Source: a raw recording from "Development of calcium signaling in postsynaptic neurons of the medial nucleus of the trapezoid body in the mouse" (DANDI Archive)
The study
The MNTB is an auditory brainstem relay of glycinergic neurons, each driven by a giant glutamatergic synapse, the calyx of Held. The authors imaged calcium in brainstem slices from mice aged one day to three weeks, spanning hearing onset at about day 12, during transmitter receptor agonists or trains of electrical stimuli, to ask how calcium signalling through these receptors changes with age.

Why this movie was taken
It is a postnatal day 2 recording (sex unknown) with GABA and glycine applied (the session label says only GABA). Drug times and doses are not stored. Widefield GCaMP fluorescence brightens as calcium rises. Left: fluorescence, not bleach-corrected. Right: dF/F against each pixel's first 40 s, roughly bleach-corrected and smoothed; black is -11.1%, dark grey no change, white +33.4%. Frames are about 3 s apart, 0 to 594.8 s; pixels are binned 4x4; scale not recorded. Motion is uncorrected: paired light and dark edges suggest tissue movement, slowly darkening cells may be bleaching, and bands or uniform shifts may be optical. The linear correction makes slow changes uncertain. The picture may be rotated or mirrored.

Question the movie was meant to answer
Does calcium in MNTB cells at this age change when GABA and glycine are applied, and if so when, where and in what direction?

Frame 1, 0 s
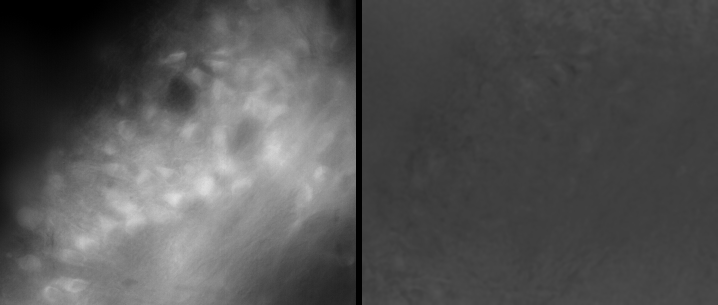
These are principal neurons of the MNTB two days after birth, packed in an oblique band of rounded, GCaMP-bright somata. Beside them runs streaked tissue, probably fibres of the trapezoid body and neuronal processes. A few cells appear as bright rims around darker centres, as expected if GCaMP is largely excluded from the nucleus; the larger dark gaps may be vessels or unlabelled cells.

In the mature circuit, each neuron is driven by one glutamatergic calyx and sends glycinergic inhibition to other auditory nuclei. At P2, calyces are only beginning to form, and hearing is about ten days away. In other immature brainstem neurons, NKCC1 loads the cell with chloride while KCC2 extrudes little, so opening GABA-A or glycine receptors lets chloride out and depolarises the cell. That could open voltage-gated calcium channels and raise calcium; if chloride is already low, or the open receptors shunt the membrane, calcium should stay flat or fall. The agonists test which holds here.

For now the neurons sit at resting calcium: dF/F is nearly uniform, with no cell standing out. This frame lies within its own 40 s baseline, so it should read near zero. Raw brightness mixes expression, depth and calcium, so brighter somata are not necessarily more active.

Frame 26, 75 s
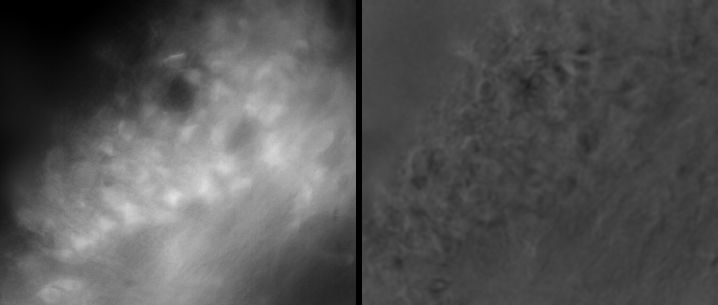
The MNTB neurons show no convincing calcium rise in this interval. No soma brightens as a whole, and there is no step or wave across the nucleus, as would be expected if a depolarising GABA or glycine response had opened calcium channels in many cells. Either the agonists have not yet reached the tissue, or they have arrived without raising calcium; without drug times these cannot be separated.

What does develop, gradually from about 36 s, is a mottling of the cell band, with soma-sized darker patches beside paler rims, while the fibre tract changes less. The somata also lose their sharp outlines, including the cell with the bright rim and dark centre at the edge of the band. Together these suggest the slice is slowly shifting or leaving focus, perhaps as it settles or solution flow changes. The darker patches are therefore weak evidence for falling calcium, though bleaching or a small real decrease in some neurons remains possible.

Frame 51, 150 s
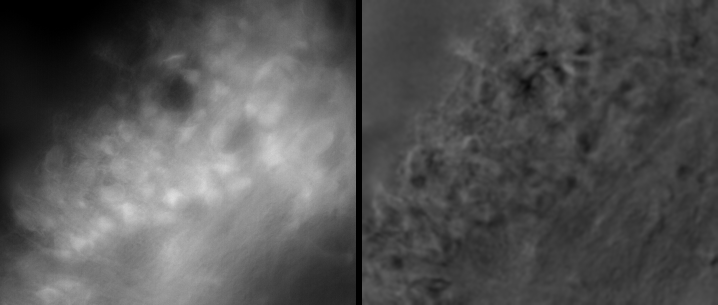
The MNTB neurons still show no clear calcium response: no group of somata brightens together, and no soma stands out with the rapid, whole-cell rise expected from calcium channel opening. If the agonists are already present, any depolarisation is too weak to produce a detectable calcium signal; if not, this is still rest.

The earlier mottling deepens slowly until about 126 s, keeping the same pattern. Its strongest dark patch lies within the large unlabelled gap, probably a vessel, and a light-dark pair beside it follows the thin bright process there. A gap with little GCaMP cannot be reporting neuronal calcium, so slow tissue movement or focus change remains the better explanation.

From about 138 s, the outer margin of the cell band becomes slightly paler while the dark patches persist. This might be the start of a small calcium rise in cells or neuropil there, but it is diffuse and only slight, so drift or an optical shift could equally produce it.

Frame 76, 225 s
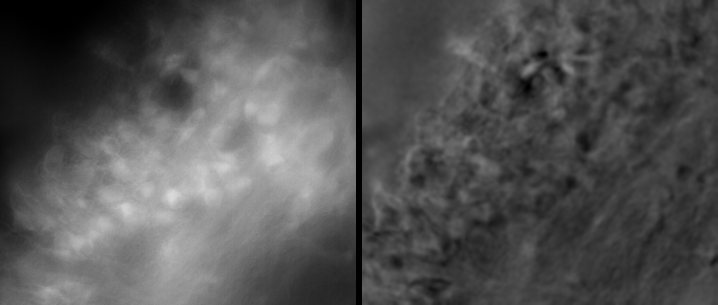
One MNTB neuron produces a brief calcium rise, the first convincing cellular signal so far. A rounded soma in the outer half of the band brightens at 171 s, peaks about 8% above its starting level at 177 s, and has mostly recovered by 186-189 s. In raw fluorescence it shows as a rim around a darker centre, which fits cytoplasmic GCaMP excluded from the nucleus, and tissue movement would not brighten one cell while its neighbours stay unchanged. A short burst of firing opening voltage-gated calcium channels, or release from internal stores, could produce it. Because it is solitary and brief, it is probably spontaneous, though an early agonist effect cannot be excluded.

Two slower, local rises follow. An elongated, soma-sized patch beside that cell gains about 4% between roughly 195 and 225 s, and a small structure at the edge of the probable vessel gains about 5% between 210 and 225 s. Neither brightening has a matching dark edge, so local calcium is a likelier cause than tissue shift, although the vessel-edge structure need not be a principal neuron. The rest of the population shows no shared response.

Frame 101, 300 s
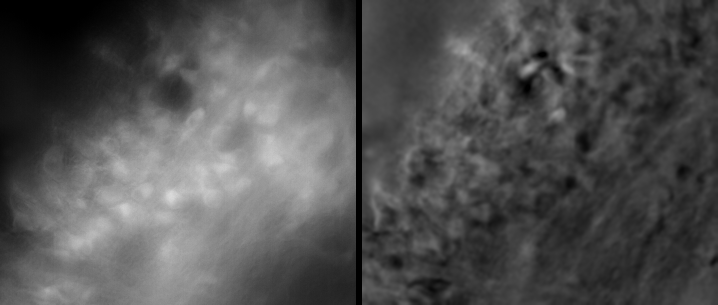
Single MNTB cells now raise calcium one at a time, with strikingly different time courses. An elongated, soma-sized cell close to the probable vessel climbs by about 6% between 225 and 258 s and stays near that level through 300 s. A rounded soma in the middle of the band instead gives two small rises of about 2%, near 231 and 267 s, each over within roughly 10-25 s. A soma in the outer half of the band jumps by about 4% at 252 s, between one frame and the next, and holds. At 288 s a soma at the border with the fibre tract rises by about 3%.

The repeated brief rises fit short bursts of firing or store release. The held rises fit maintained depolarisation with continuing calcium entry, store release followed by store-operated entry, or failing calcium control in a damaged slice cell. The elongated cell may not even be a principal neuron.

The elongated patch beside the soma active at 174 s holds its level without growing much. Because each cell changes alone, without a wave or a common onset, spontaneous activity explains this at least as well as an agonist reaching the whole nucleus.

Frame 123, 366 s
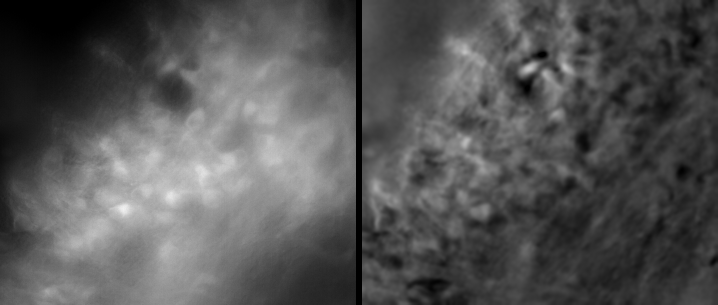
Many MNTB neurons now raise calcium within about 40 s, the first change that looks shared. The mid-band soma gives one more small, brief rise at 309 s. From about 312 s a rounded, soma-sized area beside the probable vessel climbs steadily, by about 11% in 50 s. A soma in the deeper part of the band then jumps at 330 s. At 342 s two cells jump together: the same outer soma that fired briefly at 174 s, and the mid-band soma that had given the brief rises. Both now stay raised instead of recovering. Two somata at the border with the fibre tract follow at 348 and 351 s; the first is already falling by 366 s.

The elongated patch first seen to rise by 225 s brightens again, with pale, process-like extensions. The surrounding cell band also rises diffusely, by about 4% from 324 to 366 s, while the fibre tract, the opposite part of the nucleus and the cell-poor tissue stay flat. Its confinement to one region favours calcium in neuropil and out-of-focus cells over a lamp or focus change.

The switch from brief to sustained rises in the same cells suggests stronger, maintained depolarisation. Agonist washing into chloride-loaded neurons could do this, but spreading network activity or failing ion balance could too. The elongated cell near the vessel loses contrast against its surroundings.

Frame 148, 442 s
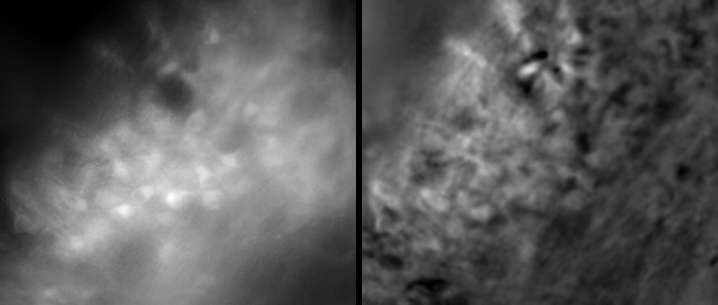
More MNTB neurons join one by one, so the calcium rise is spreading through one part of the nucleus. Somata jump between one frame and the next or within a few frames: one at the border with the fibre tract at 384 s, one near the probable vessel at 396 s, one in the outer half at 420 s and another at the tract border at 429 s. Pale, process-like tissue at the nucleus margin climbs more slowly from about 391 s. In the outer pair, one member rises from about 420 s and stays raised, while the other rises and dips before jumping again at 427-430 s.

Some cells repeat rather than hold. The tract-border soma that rose at 348 s is nearly back to its starting level by 415 s, then jumps again at 439 s; another border cell rises from about 394 s, sinks by 430 s and rises once more. Such relapses point to individual cells crossing a threshold repeatedly, as in bursting, rather than to a simple drug-driven plateau in every cell. The deep soma and the soma active at 174 s stay raised.

The surrounding band gains about 4% more while the fibre tract stays flat. Agonist wash-in with different chloride levels or thresholds could produce this staggered recruitment, and growing network activity remains an alternative. Tissue now shifts by roughly a tenth of a soma near the vessel, so slow edge changes there are less secure than the abrupt soma-shaped rises.

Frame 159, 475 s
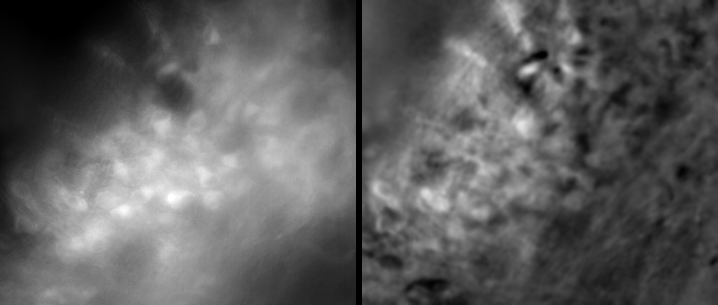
Two more MNTB neurons join abruptly, at opposite sides of the band and almost together. A soma at the border with the fibre tract begins rising at about 463 s and gains some 7% by 469 s, then starts to fall by 475 s. A rounded soma where the cell band meets the probable vessel jumps by about 9% between 463 and 466 s and is still bright at 475 s. Neither spreads to the cells between them, and the tissue hardly moves during these seconds, so these are most likely real calcium rises within single cells.

A jump within one 3 s interval suggests that the cell crossed a threshold, probably for firing or opening voltage-gated calcium channels, though store release could look similar. One member of the outer pair also steps up at about 451-454 s and keeps climbing, and the mid-band soma that was raised at 342 s steps higher at about 456 s, as if calcium entry were again outpacing clearance.

The surrounding band keeps rising slowly while the fibre tract stays flat. Slow agonist build-up could produce this in cells with different chloride levels or thresholds. However, such scattered, one-by-one recruitment would also fit spontaneous or network activity, and many somata still show no distinct rise.

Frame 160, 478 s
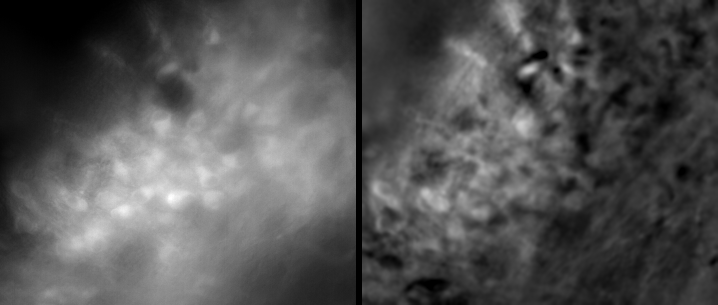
The MNTB neurons keep their raised calcium relative to their neighbours over these 3 s, and no new cell jumps. The vessel-side soma and the outer soma or touching pair do dim, but so does almost the whole field in this single step: the cell band and the cell-poor tissue outside it lose about 3%, and the fibre tract nearly 2%. Tissue without responding neurons cannot clear calcium in step with them, so this is most likely an optical change rather than recovery. It does not mark washout of the agonists.

The vessel-side soma has now been bright for about 12 s. That is still too short to tell a sustained response from a brief transient like the one at 174 s, which was mostly over within 15-18 s. If its calcium stays up while the agonists are present, maintained depolarisation with continuing calcium entry becomes more likely; a quick return would favour a short burst of firing or store release.

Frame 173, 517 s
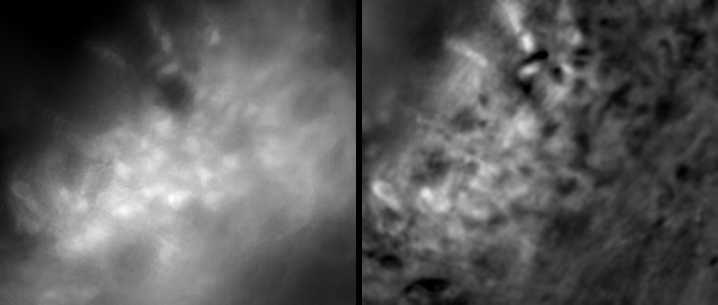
The vessel-side soma keeps its calcium raised for about 50 s, with little decline after 478 s, so it is not a brief transient like the one at 174 s. Maintained depolarisation with continuing calcium entry now seems more likely than a single short burst, although prolonged store release could look similar.

Recruitment continues around it. A mid-band soma finishes a slower climb by about 490 s. A soma-sized area on the other side of the probable vessel jumps by about 6% at 484-487 s and stays up. A cell or process at the vessel edge gives a brief rise at 499 s, gone within about 6 s. From about 504 s a narrow, elongated patch beside the vessel-side soma brightens within a few frames; it could be the soma's own dendrite or a neighbouring cell. The oval cell at the far end of the band starts a steeper rise at about 514 s, showing as a rim around a darker centre in raw fluorescence. A small body beside the vessel climbs over about 20 s, but tissue is shifting there, so that one is less secure.

The cell band rises a few percent more than the fibre tract. Movement by around a tenth of a soma cannot make whole somata jump between frames. Persistent, still-growing activation fits depolarising GABA and glycine, but without drug times, network activity remains possible.

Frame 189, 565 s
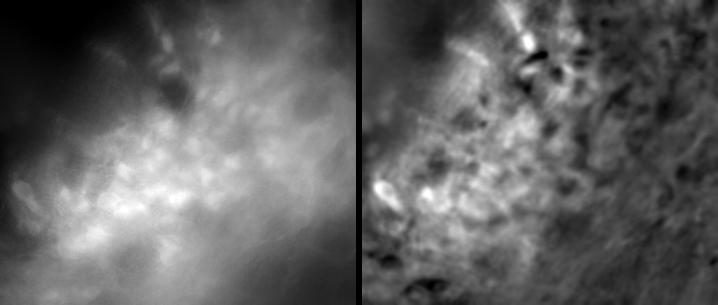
The responding MNTB neurons keep their calcium raised, and a few new cells still join. The oval cell at the far end of the band makes most of its climb by about 530 s, then creeps upward. Its tapering end stays near its earlier course until about 556 s and only then begins a steep rise of its own, some 40 s after the cell body. A cell in the deeper part of the band near the outer pair jumps by about 5% at 529 s and has lost part of that by 544 s. At the vessel edge, the cell or process that rose briefly at 499 s jumps by about 6% at 556 s and this time stays up. The vessel-side soma and the narrow patch beside it stay bright.

The delay at the oval cell suggests that calcium entered its soma first and its proximal process later, or that the tapering end belongs to another cell. Maintained depolarisation by agonists that have not washed out could sustain both, and failing calcium control in this cell is also possible.

The cell band gains about 3% by 565 s, but the fibre tract gains about 2% and the opposite part of the nucleus nearly as much. Most of this diffuse paling is therefore shared and could be optical. Persistent dark patches still give no convincing evidence of falling calcium.

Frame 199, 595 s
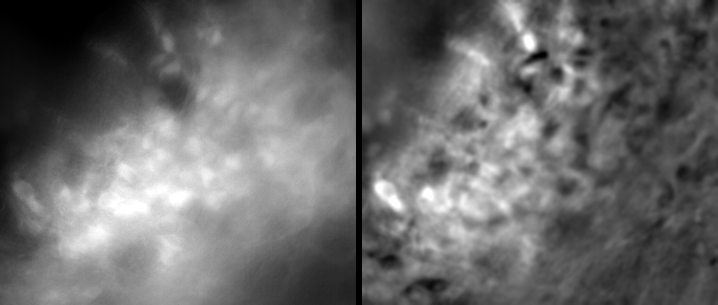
The MNTB neurons end the recording with calcium still raised, and no clearly new responder appears. The tapering end of the oval cell is the main change: it gains another 7% or so by 585 s and then levels off, catching up with the cell body, which rises only slightly. The outer touching pair strengthens a little and then holds. The vessel-side soma and its narrow neighbour persist, so calcium entry or release still roughly balances or exceeds clearance, with no sign of recovery. The whole field also pales by about 2%, fibre tract included; the cell band no longer gains on tissue outside the response.

Over the whole movie, the direction is upward. A few cells rose alone between 171 and about 310 s, some only briefly; from about 330 s at least twenty rose one after another, mostly in abrupt single-cell jumps, and most stayed raised. This fits GABA and glycine depolarising chloride-loaded neurons enough to open calcium channels. Such staggering is slower than a uniform drug response would be, however. Many somata show no distinct response, and without drug times, visible washout or receptor block, network activity or declining cell health cannot be excluded. No neuron shows a convincing calcium fall below baseline.

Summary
In the newborn MNTB, principal neurons may still hold enough chloride for GABA-A and glycine receptors to depolarise them, opening voltage-gated calcium channels. Activity starts sparsely: one soma gives a brief transient at 171-189 s, a mid-band soma gives three small ones near 231, 267 and 309 s, and several other cells rise singly between about 195 and 290 s. From about 330 s at least twenty cells raise calcium one after another. Many jump by roughly 4-9% within one or two frames, while an oval cell and tissue near the margin climb over tens of seconds. Most stay raised to 595 s, so entry or release matches or exceeds clearance; a few fall back and rise again. The cell band also rises diffusely, ending about 15% above the opposite part of the nucleus and the fibre tract. Two effects limit the reading: nearly the whole field drops 2-3% in one step at 478 s and pales again after about 540 s, and tissue drifts by about a tenth of a soma, reversing direction in the second half, so slow edge changes are less secure than abrupt soma-shaped ones.

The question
Partly answered. Calcium rises in a large subset of cells in one part of the MNTB band, mainly from about 330 s to the end; many somata show no distinct change, and none shows a convincing fall. The best evidence is the deep soma at 330 s, two somata jumping together at 342 s, and the vessel-side soma, which jumps between 463 and 466 s. The frame at 150 s shows the state before any of these. The direction fits depolarising GABA and glycine, as reported for another mouse brainstem network at about this age (PMC4585146). Without drug times, washout or receptor block, the movie cannot show that the agonists caused it, or separate the two transmitters.

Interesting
First, the same cells can switch from brief to sustained rises. The soma that fired at 171 s and the mid-band soma with small transients both jump at 342 s and then hold, and a tract-border soma rises at 348 s, recovers, and rises again at 439 s. Depolarisation may first reach threshold intermittently and later be maintained. I am confident of the timing, unsure of the cause; recording voltage and calcium together, with agonist timing marked by a tracer dye, would test it.

Second, the rises lie in one part of the band, while the opposite part shows almost no soma-shaped events. This could reflect a maturation gradient along the tonotopic axis, uneven drug access, focus or slice health. I am confident of the pattern here, not its meaning. Marked slice orientation, focus-corrected imaging and repeated slices would test it.

Third, the oval cell's body rises from about 514 s, but its tapering end rises only from about 556 s, and neither recovers. Calcium may reach the proximal process later, the end may be a different cell, or the cell may be losing calcium control. Washout, calcium-channel or NKCC1 block, store depletion and a viability dye would distinguish these.

